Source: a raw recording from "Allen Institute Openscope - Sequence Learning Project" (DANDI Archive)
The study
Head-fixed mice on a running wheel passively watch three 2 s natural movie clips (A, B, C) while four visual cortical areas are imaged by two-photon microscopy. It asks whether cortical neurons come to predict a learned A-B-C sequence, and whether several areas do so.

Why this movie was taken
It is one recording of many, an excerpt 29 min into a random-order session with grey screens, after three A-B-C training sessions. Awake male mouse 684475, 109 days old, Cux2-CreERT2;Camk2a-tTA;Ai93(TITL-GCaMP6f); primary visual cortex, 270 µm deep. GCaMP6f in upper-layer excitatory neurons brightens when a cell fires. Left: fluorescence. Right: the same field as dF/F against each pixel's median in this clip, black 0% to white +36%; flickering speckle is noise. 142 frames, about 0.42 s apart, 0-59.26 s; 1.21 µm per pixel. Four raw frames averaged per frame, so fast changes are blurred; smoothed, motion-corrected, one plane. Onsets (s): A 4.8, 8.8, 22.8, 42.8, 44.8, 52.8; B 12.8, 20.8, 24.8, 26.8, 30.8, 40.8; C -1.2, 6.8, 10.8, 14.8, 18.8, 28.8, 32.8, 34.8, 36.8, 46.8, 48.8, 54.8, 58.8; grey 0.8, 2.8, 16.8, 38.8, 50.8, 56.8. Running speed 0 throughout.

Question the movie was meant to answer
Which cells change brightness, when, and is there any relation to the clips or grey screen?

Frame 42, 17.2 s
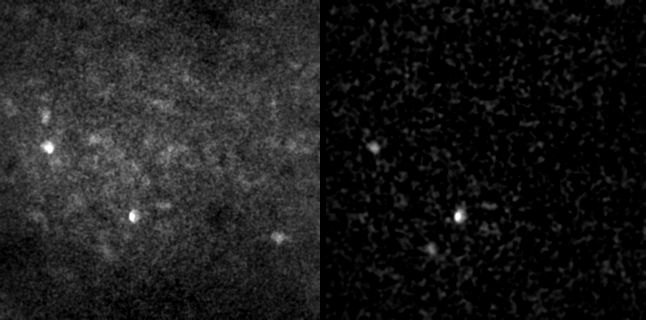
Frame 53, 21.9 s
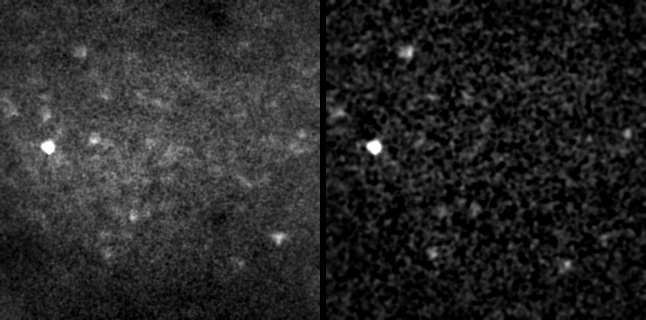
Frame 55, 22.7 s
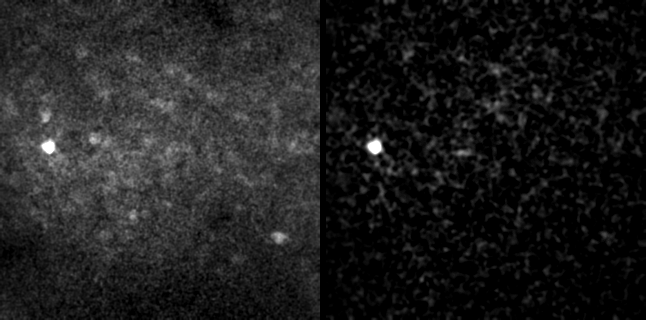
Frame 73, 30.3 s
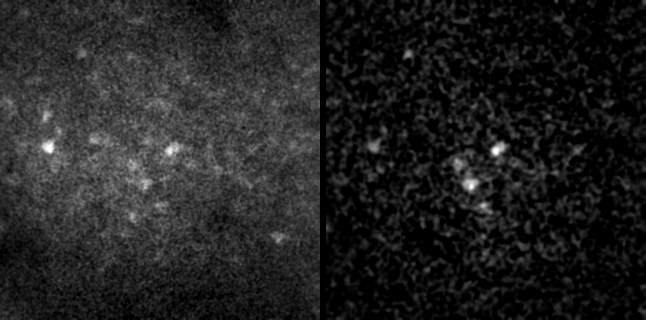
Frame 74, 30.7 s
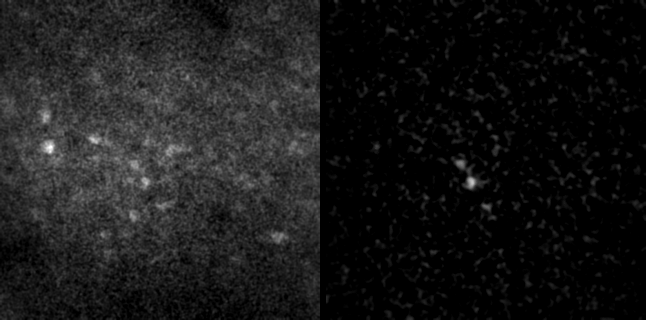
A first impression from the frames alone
Left cell fires in C mainly when C follows B, the trained transition. Seen in frames and earlier notes: the left cell re-brightened about 1-1.7 s into all three Cs that directly followed B (16.0, 29.8 and 34.5 s). It was not clearly active in Cs that followed A (6.8, 10.8, 46.8 and 54.8 s, with at most a weak trace at 8.4 s) or grey (18.8 s and the start of 58.8 s). Cs that followed C were mixed: residual signal at 35.3 s, firing at 38.2 s, and nothing after 48.8 s. Rises from lower levels at 16.0 and 29.8 s need new spikes, so lingering B signal is not enough. Inference: this apparent C firing may depend on the history B-then-C, which belongs to the learned A-B-C order. A B-triggered period of raised excitability lasting a few seconds is the simpler alternative.

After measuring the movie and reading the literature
One cell's C responses: too few to show sequence memory
In one minute of imaging, one mouse visual-cortex cell fired late in clip C in 3 of 3 cases after clip B and 1 of 8 otherwise, but with so few trials, and only 1 of 11 such cases on two other days, this cannot be told apart from a cell that is simply responsive at some times and quiet at others.

The deciding tests could not be run: there is no full-session event record, no pre-training movie of this cell and no pupil or eye trace. What follows concerns one cell.

The left cell is a bright layer 2/3 neuron in V1 that had a clear event in 5 of 6 B clips by the late window or earlier in all six. It also showed a late event in 3 of 3 Cs after B and 1 of 8 other Cs. Only the first of the three is a large jump, from 19 to 66% at 14.8 s + 1.2 s. The other two barely pass threshold and match a sub-threshold A-to-C rise if calcium decays slowly.

B is not strictly needed. C after C at 36.8 s gave a +39 step, comparable to some B responses, and in rec_16014980 C after A gave an event. Time also tilts the comparison: three non-B Cs fall after 44 s, when the cell is nearly silent. Before 44 s the contrast is 3/3 to 1/4 (p 0.14), and allowing for all clip-and-predecessor pairs gives p 0.13.

I relocated the cell on two other days. A late C event followed B in 0 of 1 and 1 of 10 cases. These are weak negatives, because B evoked an event before only one of those Cs, and that C did respond. Pooled, C followed a responding B with a late event 4 of 4 times, against 1 of 4 for A or grey (p 0.14). This goes against a simple chance account, but was grouped after the fact. Conversely, a late-C response independent of B is not shown either: 2/15, against 1/20 in A or grey.

Could processing have produced it? Averaging four raw frames and smoothing cannot create the 14.8 and 36.8 s jumps, but blurs whether the two marginal trials hold new spikes. Clipping flattens peaks, and a plane-depth change cannot be excluded, while lateral motion can. Excerpting matters most: 59 s of a roughly 70-minute session supplied three B-to-C trials and no B-to-grey.

I favour shared gain: B and C responses appear together in active periods (about 60%). Unlearned facilitation after B is about 20%, learned B-to-C dependence about 8%. The nearest paper opened, PMC10849505, found little order-violation response in the same layer; PMC8397750 reports timed movie responses of variable gain. No paper on this dataset was found. Nothing new is established.

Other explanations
1. Learned B-then-C dependence (finder). For: 3/3 v 1/8; 4/4 Cs after a responding B. Against: strong C event after C (36.8 s), C event after A on the other day (54.8 s); 0/1 and 1/10 B-to-C elsewhere, though in 10 of those 11 B evoked no event, so they are weak negatives; contrast-corrected p 0.13. Learning itself is untested: no pre-training movie, and B-to-A or C-to-C were not compared before training. About 8%.

2. Unlearned facilitation or raised excitability for seconds after a B response. For: the same 4/4, and B-to-A at 46.8 s in rec_16014980 stays high (late event). Against: A after B only decays at 22.8 and 42.8 s (53, 46, 38, 32; 31, 25, 17, 15, 10%); grey after B 0 of 4 late events in rec_16014980, though B evoked an event in only 1 of those 4; the main movie has no B-to-grey. About 20%.

3. Lingering B calcium. Cannot give the 14.8 s jump from 19 to 66%; may inflate the marginal 28.8 and 32.8 s trials. About 5% as the whole account.

4. Overlapping neighbour. A B-active soma lies about 7 px away in rec_16014980 (46-47,150 v 54,147); its position in the main movie would be about (41,150), and main event centroids stay at 47.9-48.8, 146-147. The ROI still correlates 0.65 with that spot, as expected from spill of the bright cell. About 3%.

5. Motion, brightness, display or processing artefact. Shift at most 0.2 px; correlation with field brightness 0.25. About 4%. Arousal acting on gain is part of the best explanation and untested.

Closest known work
Nearest opened: PMC10849505 (passages). Same area, layer, method and question: multi-day sequence training, then the same element in trained and untrained order. It found little evidence for unexpected-order (substitution) responses but raised activity at an omitted element. Differs: 250 ms gratings, population statistics, baseline day. Left as new here: at most one cell with 3 of 3 B-to-C trials in natural clips, not established.

PMC8397750 (opened in passages): V1 L2/3 responses to a natural movie are timed episodes with variable gain across trials and weeks. Same in kind as the intermittency here; one repeated movie, no predecessor manipulation; timing there is stable, whereas B timing here differed between days.

PMC10619982 (opened in passages): nearly all thalamo-cortical visual cells have movie-fields, and scrambling order spares visual-cortex selectivity far more than hippocampal. Not a test of clip order.

PMC2860500, PMC2785877 (not opened, abstracts): area 17/18 and V1 responses depend on or retain preceding images, so an effect of the previous stimulus would not itself be new.

PMC9981605 (not opened, abstract): unexpected grating transitions enhance V1 orientation gain.

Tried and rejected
- A fixed late-C field that needs no B, my first reading: not supported (2/15 C v 1/20 A or grey, p 0.56). Withdrawn as the main explanation.
- Reading the other movies as clean failures to repeat: rejected, because B evoked an event before only 1 of the 11 B-to-C trials there.
- Active state as judged by any event in the previous clip, for C not after B: 0 of 1, no power.
- Whole-soma ROI in rec_16014980: clipped and mixed with a neighbour; replaced.
- Population effect: 1 of 39 spots at p no more than 0.05, and that spot (44,149) is this cell's edge; 0 of 77 and 0 of 66 in the other two random-order movies, which have one B-to-C trial each and no power.
- Decay factor 0.6-0.9: 16.0 and 38.2 s events robust, 28.8 and 32.8 s marginal.
- Training-movie phase average: C at +1.0-1.5 s shows 4.5 +/- 1.8, similar to A at +1.0-1.5 s (4.4 +/- 3.5) and below early B (9.3 +/- 4.3); weak and uncorrected.

